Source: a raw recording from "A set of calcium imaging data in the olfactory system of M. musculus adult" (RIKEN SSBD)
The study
Two-photon GCaMP imaging in living adult mice, at several stages of the olfactory system, comparing activity during nasal airflow (natural breathing, artificial sniffing or continuous flow) and during odors at several dilutions.

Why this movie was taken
It is one trial of a series that includes odor and increased-airflow trials; this one is labelled amyl acetate 1:2000 (inferred from 'aa2000'). The tissue is olfactory bulb glomeruli, with signal inferred to be from mitral/tufted cell dendrites; GCaMP variant and genotype are not given. Artificial sniffing is inferred, one cycle per 0.6 s. Both panels show the same 509 x 24 µm strip (0.66 µm per pixel, enlarged 3x). Top: gray fluorescence, fixed contrast, lightly smoothed. Bottom: dF/F against the 36-41 s mean, 4 µm blur: black no change, red +30%, yellow +80%, white +150% or more, blue -25%, cyan -50%. Frames are 0.106 s apart, each the mean of 3 scans, covering 36.0-63.9 s of 70 s. Stimulus times are not recorded; onset near 43 s is only inferred from sampled trials of the series, and the end is unknown. No motion or bleaching correction, and detector offset was not subtracted, so tissue shifts can mimic signal and percentages are approximate.

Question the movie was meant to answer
Does fluorescence along the strip change around the odor period, where and when, and is there any rhythm at the sniff cycle?

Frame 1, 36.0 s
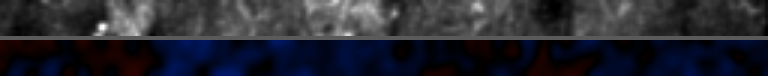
The strip crosses part of the glomerular layer of a living mouse's olfactory bulb, where each glomerulus gathers the axons of sensory neurons that express one odorant receptor. Those axons release glutamate onto the apical tufts of mitral and tufted cells, and local periglomerular and short-axon cells sharpen or suppress the transfer. The GCaMP signal, inferred to come from the mitral/tufted tufts, rises when depolarization and spiking let calcium in, so it reports the bulb's output neurons with a lag of some tenths of a second. From other work, sensory neurons respond to airflow pressure as well as to odor [PMC12506969], so each artificial sniff can pace these tufts even in clean air. This trial probably asks what dilute amyl acetate adds to, or takes from, that airflow-driven activity.

The tufts are now in their pre-odor state. Two patches of brighter neuropil, about 35 and 60 µm along the strip, are probably glomeruli cut by the narrow field, with dimmer neuropil and dark gaps, perhaps vessels or interglomerular borders, between them. Calcium sits close to the reference level: much of the strip is slightly below it, and a few places, including the first bright patch, are slightly above. Such weak differences could be sniff phase, spontaneous activity, noise or tissue shift, and one frame cannot show rhythm.

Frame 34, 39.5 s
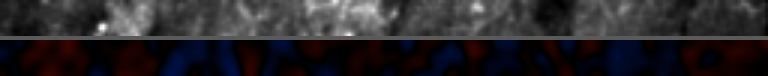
The tufts already work to a sniff rhythm before any odor is expected, and the first bright glomerulus adds a burst of its own. Neuropil between the two bright glomeruli, the second glomerulus, the tufts just before the last gap and the tissue before the first glomerulus swing about 3-5% either side of reference every 0.6 s. The peaks are staggered: the neuropil between the glomeruli leads the second glomerulus by about 0.1 s, and the tissue before the first glomerulus trails by another 0.1 s. Sniff-paced airflow probably drives sensory axons at a receptor-specific phase. Shared brightness change would not be staggered, and the tufts before the wide gap stay flat although their tissue moves as much, so lateral movement is an unlikely cause. The far-end tufts have no rhythm yet.

The first glomerulus rises to almost 20% above reference at 36.5 s, stays there for about half a second, and is near reference by 37.2 s and about 10% below by 37.8 s. The rise fills its tuft and stops at its edges, and the second glomerulus does not join in, so sister dendrites were probably depolarized together by a spontaneous burst or one stronger input. In other work, gap junctions, glutamate spillover and external tufted cells synchronize sister cells. The burst does not return with each sniff.

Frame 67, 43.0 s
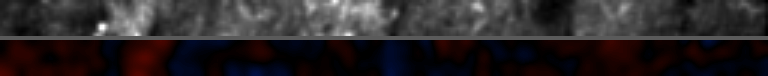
The first bright glomerulus swings between bursts of activity and a quieter state, while other tufts simply keep their sniff rhythm. Its whole tuft rises to about 15-17% above reference at 40.0-40.1 s, falls below reference by 40.7 s, and reaches about 20% below at 41.6 s. After a partial recovery near 41.9 s it returns to 15-20% below until 42.8 s. The earlier transient was therefore not isolated. The second bright glomerulus reaches only about 5% at 40.0 s, no more than in its other sniff cycles, so it does not share the burst.

The dip probably means less calcium entry, from fewer bursts, weaker input or local periglomerular inhibition. The reference average includes bursts, so a resting tuft can fall below it without active suppression.

By 43.0 s the first glomerulus is back slightly above reference. This could be another weak burst; a rise of this size is not yet evidence of odor. The swings outlast one sniff and are irregular, so they are not a simple sniff-locked rhythm, unlike the steady 0.6 s cycle of the neuropil beside it.

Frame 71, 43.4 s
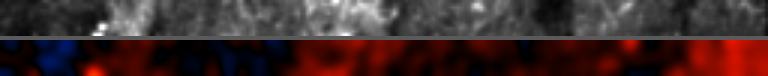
The output-neuron tufts beyond the last dark gap, at the far end from the first bright glomerulus, begin a joint calcium rise, probably the first sign of odor drive. This dim neuropil, until now flat and without a sniff rhythm, is about 5% raised at 43.3 s and roughly 20% above reference by 43.4 s. The second bright glomerulus, slightly below reference at 43.2 s, reaches about 10%, while the first stays only weakly raised without a new burst.

Sensory axons expressing receptors sensitive to amyl acetate would release glutamate in some glomeruli sooner or more strongly than in others, which fits this uneven recruitment. The size still matches the first glomerulus's earlier bursts; what is new is which tufts take part. A strong inhalation could also do this, but the far-end tufts ignored every earlier sniff, and the neuropil between the glomeruli, which follows airflow, does not rise beyond its usual swing. The small hot spot beside the first glomerulus sits on a very bright structure, so slight movement could explain it. Persistence over later sniffs would favor odor.

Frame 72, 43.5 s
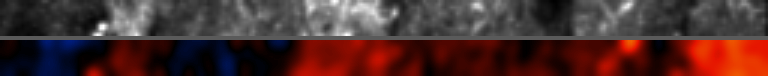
The far-end tufts keep gaining calcium steeply, moving from roughly 20% above reference to about 35%, locally 45%, in a tenth of a second. This exceeds the first glomerulus's earlier bursts, which strengthens the case for odor drive. The rise fills the neuropil up to the dark gap and also shows as brighter raw fluorescence, as expected if many sister dendrites are depolarized together by glutamate from one set of sensory axons. GCaMP lags and sums calcium, so the continued climb probably reflects a spike burst already under way.

The second bright glomerulus gains less, reaching about 17%, and the first stays weakly raised. Neuropil before the first glomerulus remains about 5% below reference, which argues against a shared brightness change. On the near side of the last gap, a small spot reaches about 45% along a bright, thin process, perhaps one strongly active dendrite, though slight movement could add to it. A single strong inhalation is still possible.

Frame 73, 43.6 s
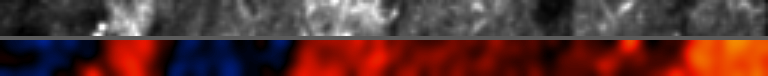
The first bright glomerulus now joins in: its whole tuft jumps from roughly 10% to nearly 30% above reference in a tenth of a second, about 0.2-0.3 s after the far-end tufts began to rise. Its dendrites brighten in place and the rise stops at the glomerular border, so many sister dendrites probably received a shared burst of input. The delay could mean that its sensory axons are less sensitive to amyl acetate or were recruited later in the sniff. Yet this glomerulus also burst before the odor, so a spontaneous or airflow-driven burst remains possible.

The far-end tufts climb further, to about 45%, still the strongest response, while the second bright glomerulus edges up to just over 20%. The neuropil between the two bright glomeruli stays slightly below reference, within its usual sniff swing, so the activation remains selective and no stronger airflow is evident. The small spot near the last gap has stopped gaining, unlike the far-end tufts.

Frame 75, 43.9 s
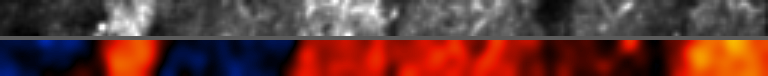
Another set of tufts joins the response: the dim neuropil between the second bright glomerulus and the wide dark gap climbs steadily from about 13% to 27% above reference. Its rise is patchy and stops around the gap, while the neuropil just beyond stays weak or drops slightly, so neighbouring tufts are still being driven selectively. This territory showed no sniff rhythm before, so its sensory axons probably respond to odor but hardly to airflow. The rise comes within one 0.6 s sniff cycle of the far-end onset, and weaker or later sensory input probably explains the delay.

The first bright glomerulus jumps to about 45%, then levels off. That is more than twice its earlier bursts, so a purely spontaneous burst is now less likely and odor drive more likely. The far-end tufts slow near 50%, and the second bright glomerulus pauses at 20-25%, as would happen if the first sniff's input is waning. The neuropil between the two bright glomeruli remains slightly below reference. Only later sniffs can show whether this recruitment persists or repeats.

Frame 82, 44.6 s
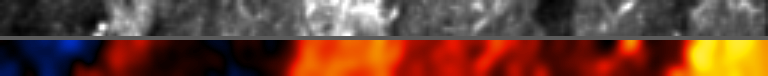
The odor-period response now splits: some tufts gain calcium in a second step, while the first bright glomerulus lets go. The far-end tufts climb from about 50% to 77% above reference between 43.9 and 44.1 s and stay there, and the second bright glomerulus steps from about 25% to 43% and holds. This step comes about 0.6-0.7 s after the first rise, which fits a second sniff adding input. Sustained activity favors odor over one strong inhalation.

The first glomerulus slips from about 45% to 30%, lingers there until 44.4 s, then drops to about 17% by 44.6 s. Its drive has probably ended, through weaker input, periglomerular inhibition or the end of a burst; slow calcium clearance cannot separate these. The tufts before the wide gap peak at about 31% near 44.0 s and have already lost a third of that.

Meanwhile the tissue before the first glomerulus has sunk to about 6% below reference and no longer returns to it with each sniff. Airflow-paced input to these tufts has probably been suppressed, by lateral inhibition or by odor reducing their sensory drive.

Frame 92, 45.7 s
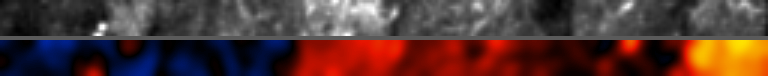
The driven tufts now lose calcium slowly with a sniff-paced ripple on top, while the first bright glomerulus goes quiet. The far-end tufts stay near 78% above reference until 44.9 s, dip to about 66% at 45.1 s, recover to 73% at 45.3-45.4 s, then drop to about 60% by 45.7 s. The second bright glomerulus dips and partly recovers alongside them. The far-end dips lie 0.6 s apart, and these tufts had no rhythm before odor, so each sniff probably renews odor input rather than air alone. The tufts before the wide gap decline from about 22% to 16% with almost no ripple, which argues against shared movement and suggests a more tonic drive there. The downward trend may reflect adapting sensory axons, presynaptic inhibition or fading odor.

The first glomerulus crosses reference by 44.9 s and sinks to about 15% below at 45.4 s, before partly recovering. Its earlier dip was as deep, so this low state need not be odor-evoked inhibition. The tissue before it stays steadily 6-9% below reference.

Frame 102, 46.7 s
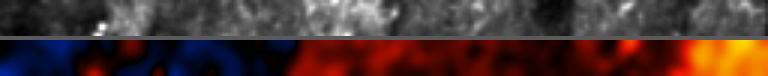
The far-end tufts keep most of their response while the second bright glomerulus loses calcium faster. The far-end dendrites recover to about 65% above reference by 46.0 s, sag to about 55% by 46.3 s and return to about 60% by 46.6 s: a slow decline carried by sniff cycles rather than a steady plateau. The second glomerulus pauses near 27%, then falls to about 14%. Stronger or less adapting sensory input at the far end would explain this difference, though local inhibition could too.

The ripple continues: a third dip follows the earlier two by about 0.6 s, and both the second glomerulus and the far-end tufts recover slightly by 46.5 s. Sniff-paced renewal of input is now well supported.

The first bright glomerulus briefly reactivates at 45.9-46.1 s, averaging about 10% and exceeding 30% in only part of its tuft, then fades to near reference. A subset of its dendrites probably fired, although slight movement could make such a local rise. The tissue before it remains 6-8% below reference.

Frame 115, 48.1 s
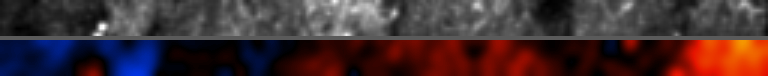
The far-end tufts still carry most of the response but keep sliding lower through sniff-paced swings. They peak near 55% above reference at 47.2 and 47.8 s, and their troughs fall from about 50% at 46.9 s to 45% at 47.5 s and 40% at 48.1 s. Odor drive probably persists while sensory release weakens.

The first bright glomerulus stays mostly below reference, near 15% down, and recovers almost to reference only at 47.7-47.9 s. With no further whole-tuft burst, its odor-period response looks transient, but its pre-odor low was as deep. The second bright glomerulus rebounds to about 20% at 47.6-47.7 s, then falls to about 6%.

Shared lows near 46.9, 47.5 and 48.1 s fit sniff pacing. Movement explains them poorly, because lateral displacement at the sniff rate is only about a tenth of a micrometre, and the tufts before the wide gap hold or rise slightly at 48.1 s. The tissue before the first glomerulus is still 7-9% below reference, so its suppression lasts as long as the far-end response.

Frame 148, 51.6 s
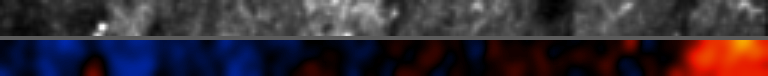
The response narrows to the far-end tufts, while the other recruited output neurons settle close to rest. The far-end dendrites swing between about 35% and 45% above reference with each sniff, and their cycle average drops only from about 44% to 38%, so the earlier slide is slowing. The second bright glomerulus touches reference in its troughs from 49.8 s but still peaks near 10%, so it averages about 5% rather than being fully at rest. The tufts before the wide gap fall from about 12% to 2-5%, with small slow rebounds near 48.7 and 51.1 s. Probably odor persists and the far-end glomerulus receives the strongest or least adapting sensory input.

The first bright glomerulus climbs only to about 5% above reference near 49.1 s, then sinks to 10-15% below, without another whole-tuft burst. The tissue before it stays 7-9% below reference, with its sniff swings roughly halved. This low began within about 0.3 s of the odor response and has stayed flat, unlike bleaching or slow drift, so these tufts are probably suppressed during odor. In other work, such suppression mostly follows a fall in sensory glutamate release rather than lateral inhibition [PMC8059884].

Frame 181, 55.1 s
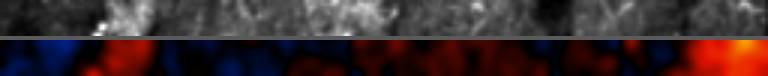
The first bright glomerulus fires again after several seconds in a low-calcium state, while the far-end tufts continue their slow decline. Its tuft sinks to about 15-18% below reference at 53.6-53.9 s, returns near reference by 54.5 s, and is about 15% above across most of its width by 55.0-55.1 s. The dendrites brighten in place up to the glomerular border, and no other glomerulus joins, so this is probably a local synchronized burst among sister dendrites.

Its size matches the pre-odor bursts, so spontaneous or airflow-driven activity may be resuming. The preceding quiet outlasted the pre-odor dips, which makes suppression during odor somewhat more plausible, with recovery or rebound now. One burst cannot prove that.

The far-end tufts still swing with each sniff around a level that eases from about 37% to 32%, probably driven by persistent sensory input, so odor drive outlasts the start of this burst. The tufts before the wide gap hover about 3-9% above reference, and the tissue before the first glomerulus stays about 8% below.

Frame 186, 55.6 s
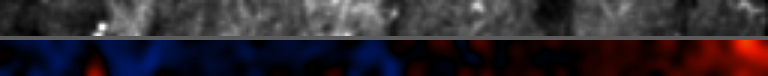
The far-end tufts now abruptly lose the calcium they had held for seconds: their average falls from about 33% to 15% above reference in half a second, fastest over the last 0.2-0.3 s. Such a drop exceeds the earlier ripple, and GCaMP clears calcium over a similar time, so spiking probably fell sharply rather than adapting slowly. Odor ending, or airflow dropping, would stop sensory glutamate release this way; a missed sniff or unusually deep trough is possible until later cycles show whether it rebounds. A spot beside a bright process stays higher, near 30%, perhaps a dendrite still active.

The first glomerulus's burst collapses alongside, from about 15% above to 7% below reference. The closeness of its burst to this fall makes a shared change in drive plausible, though its bursts are irregular. The tufts just before the last gap and the neuropil between the bright glomeruli keep cycling with the sniffs, so airflow continues, which favors odor offset and argues against uniform dimming.

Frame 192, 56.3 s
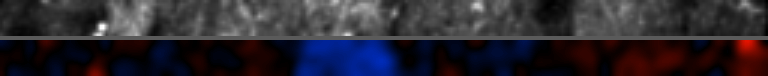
The output neurons switch into a new state: odor drive does not return, and neighbouring tufts now move in opposite directions. The far-end neuropil slips further, to about 6% above reference on average, without regaining its level for longer than a sniff cycle. A single deep trough is therefore less likely, and odor offset more so. Only dendrites around the bright process stay near 20%, from lingering activity or slight movement.

As the far-end drive ends, the tissue before the first glomerulus climbs from about 6% below to reference by 56.2 s, where it had not been since the odor response began. Its suppression is released with the odor, which ties the two together and rules out bleaching for that low. The second bright glomerulus does the opposite, sinking from about 3% to 13-15% below reference with a sharp edge at its border, its deepest low so far. Loss of tonic sensory or airflow drive, or inhibition by periglomerular or short-axon cells, could lower its calcium.

Neuropil between the bright glomeruli reaches about 5% at 55.9-56.2 s and the tufts just before the last gap about 7%, both little more than their usual sniff peaks. The first glomerulus recovers from about 13% below to reference.

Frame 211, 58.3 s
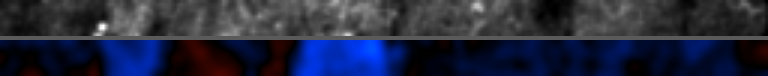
The second bright glomerulus settles into a sustained low-calcium state, while the odor-driven tufts finish returning to rest. It averages about 16-17% below reference for about three sniff cycles, with troughs near 20%, and its outline stays fixed and its neighbours are largely spared. It still swings with each sniff on top of this low, so airflow input reaches it and a missed sniff is unlikely. Lost tonic sensory drive or periglomerular or short-axon inhibition could hold it down; calcium alone cannot separate these, though in other work suppressed output usually accompanies reduced glutamate input [PMC8059884].

The far-end neuropil falls to reference or slightly below and loses its ripple, and even the dendrites around its bright process fade to near reference by 58.3 s. This strengthens the case for odor offset.

The first glomerulus rises weakly to about 12% at 57.0 s, then sinks about 15% below, resembling its earlier swings. Neuropil between the two bright glomeruli and tufts just before the last gap keep peaking every 0.6 s, and the tissue before the first glomerulus cycles around reference again. The airflow rhythm therefore outlasts the odor response.

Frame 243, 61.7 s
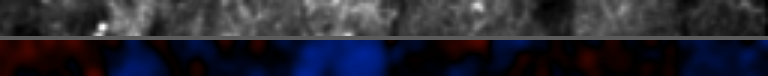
Both bright glomeruli stay in a low-calcium state after the presumed odor offset, and both ease only slightly. The second's cycle average rises from about 16% to 13% below reference, with sniff swings between roughly 10% and 20% below. The first sinks to about 22-24% below at 59.4 s, its deepest low so far, then hovers mostly 10-15% below and reaches about 6% below at 61.7 s. Both lows fill the glomerulus and stop near its border while neighbours stay close to reference, so general dimming is unlikely.

A slow recovery over seconds would suit the gradual return of tonic sensory drive or fading periglomerular or short-axon inhibition. The first glomerulus makes no whole-tuft burst anywhere in this interval.

The far-end tufts stay 3-6% below reference, without renewed response or ripple, which further supports odor offset. Neuropil between the bright glomeruli and tissue before the first glomerulus keep cycling around reference with each sniff, a few percent either way, so airflow still drives them.

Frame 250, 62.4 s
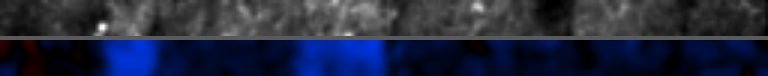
The first bright glomerulus slips back into a low-calcium state, while the second only rides its sniff cycle within the low it already held. The first nearly reaches reference at 61.9 s, about 3% below, then falls across its whole tuft to about 20% below by 62.3 s and stays there. The drop takes only about 0.4 s and stops at the glomerular border, so its sister dendrites probably stopped firing together as GCaMP cleared, through weaker input or renewed periglomerular inhibition. The second moves from about 15% below at 61.9 s to 10% at 62.1 s and back to about 16% by 62.4 s, one ordinary 0.6 s swing.

Neuropil between the bright glomeruli and tufts just before the last gap peak about 5% above reference at 62.0-62.1 s and then fade, again in their usual sniff phase. The far-end tufts take no part and stay about 4-5% below reference. By 62.4 s these rhythmic regions are all near their troughs, which explains why most of the strip lies slightly below reference.

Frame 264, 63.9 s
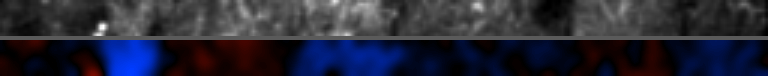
Both bright glomeruli end the movie in a low-calcium state, while airflow keeps pacing several neighbouring tufts. The first glomerulus stays about 16-22% below reference without a burst, so the drop at 62.1-62.3 s was not a brief trough. The second swings between roughly 8% and 17% below with each sniff. Lost tonic sensory drive, or lasting periglomerular or short-axon inhibition, could explain both.

Neuropil between the two glomeruli rises to about 5% above reference at 62.6-62.7, 63.2-63.3 and 63.9 s and falls to 3-5% below in between. Tufts just before the last gap peak at nearly the same times. These are the same 0.6 s cycles, at the same stagger between regions, as before odor, so the sniff rhythm runs through the whole recording, and odor did not create it there.

The far-end tufts stay about 5% below reference, with no renewed response. They give the clearest evidence for odor drive: abrupt recruitment near 43.3-43.4 s, a declining sniff-rippled plateau, and collapse near 55.5 s, presumably at odor offset.

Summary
In each glomerulus, sensory axons expressing one odorant receptor excite mitral/tufted dendrites, while local interneurons limit the transfer; GCaMP reports the resulting calcium with a lag. Throughout the movie, several territories swing 3-5% either side of their level every 0.6 s, at staggered phases, as airflow-paced input would produce. Before odor, the first bright glomerulus also burst to about 15-20% at 36.6 and 40.1 s. From 43.3-43.4 s the far-end tufts and second bright glomerulus were recruited, then the tufts before the wide gap, and the first glomerulus by 43.6 s. The far-end tufts peaked near 79% above reference at 44.2-44.9 s, then declined with a sniff ripple to about 32%, probably as sensory input adapted or odor faded. The first glomerulus peaked near 45% and let go by 44.9 s; the second peaked near 45% and averaged about 5% after 49 s. Tissue before the first glomerulus was held 6-9% below reference for the whole odor period. Far-end calcium collapsed from 55.1 to 55.6 s, presumably at odor offset. The second glomerulus then fell about 16% below reference, the first settled 10-20% below from 58 s, and both ended low.

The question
Largely answered. Fluorescence changes around the inferred odor period, and selectively: recruitment at 43.3-43.6 s, the far-end decline to 55 s, its collapse by 55.6 s, and the opposite changes before the first glomerulus show where and when. Attribution to amyl acetate remains inferred, because stimulus times are unrecorded, but a change in airflow fits poorly. In an increased-airflow trial of the same field, the neuropil between the glomeruli rose 6-10%, while the far-end tufts reached only about 14% and those before the wide gap about 9%; here the neuropil between did not rise. A 0.6 s rhythm is clear before, during and after odor in the neuropil between the glomeruli, the second glomerulus, the tufts before the last gap and the tissue before the first glomerulus. The far-end tufts show it only during odor, and the tufts before the wide gap never do. Fixed phase differences and small lateral movement argue against a brightness or movement artifact, though movement in depth was not measured.

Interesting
1. Tufts before the first glomerulus were suppressed with a sharp onset and release matching the far-end response, and their sniff swings roughly halved, whereas increased airflow raised them 5-9%. Odor may reduce their sensory drive, as in other work [PMC8059884], or recruit lateral inhibition. The drop is fairly certain in this trial; its cause is not. Repeat trials with imaging of sensory axons or glutamate, and local GABA receptor block.

2. The second bright glomerulus dropped below its pre-odor level as the far-end response ended. It reached the same low, about 15% below, after increased airflow without odor, where it was already below reference from about 47 s. The low is therefore probably not odor-specific; lost tonic drive after adaptation, or inhibition, could explain it. Vary stimulus length and add clean-air blanks.

3. The first bright glomerulus burst before odor, responded briefly, then made no whole-tuft burst until 55.0 s, although under increased airflow it burst repeatedly. Odor may suppress its irregular bursting. It also burst near 54.5-55.3 s in the airflow trial, so the burst at 55 s may reflect a shared event near stimulus end, or chance. Confidence is low; compare burst rates across many odor and blank trials with recorded valve and sniff times.

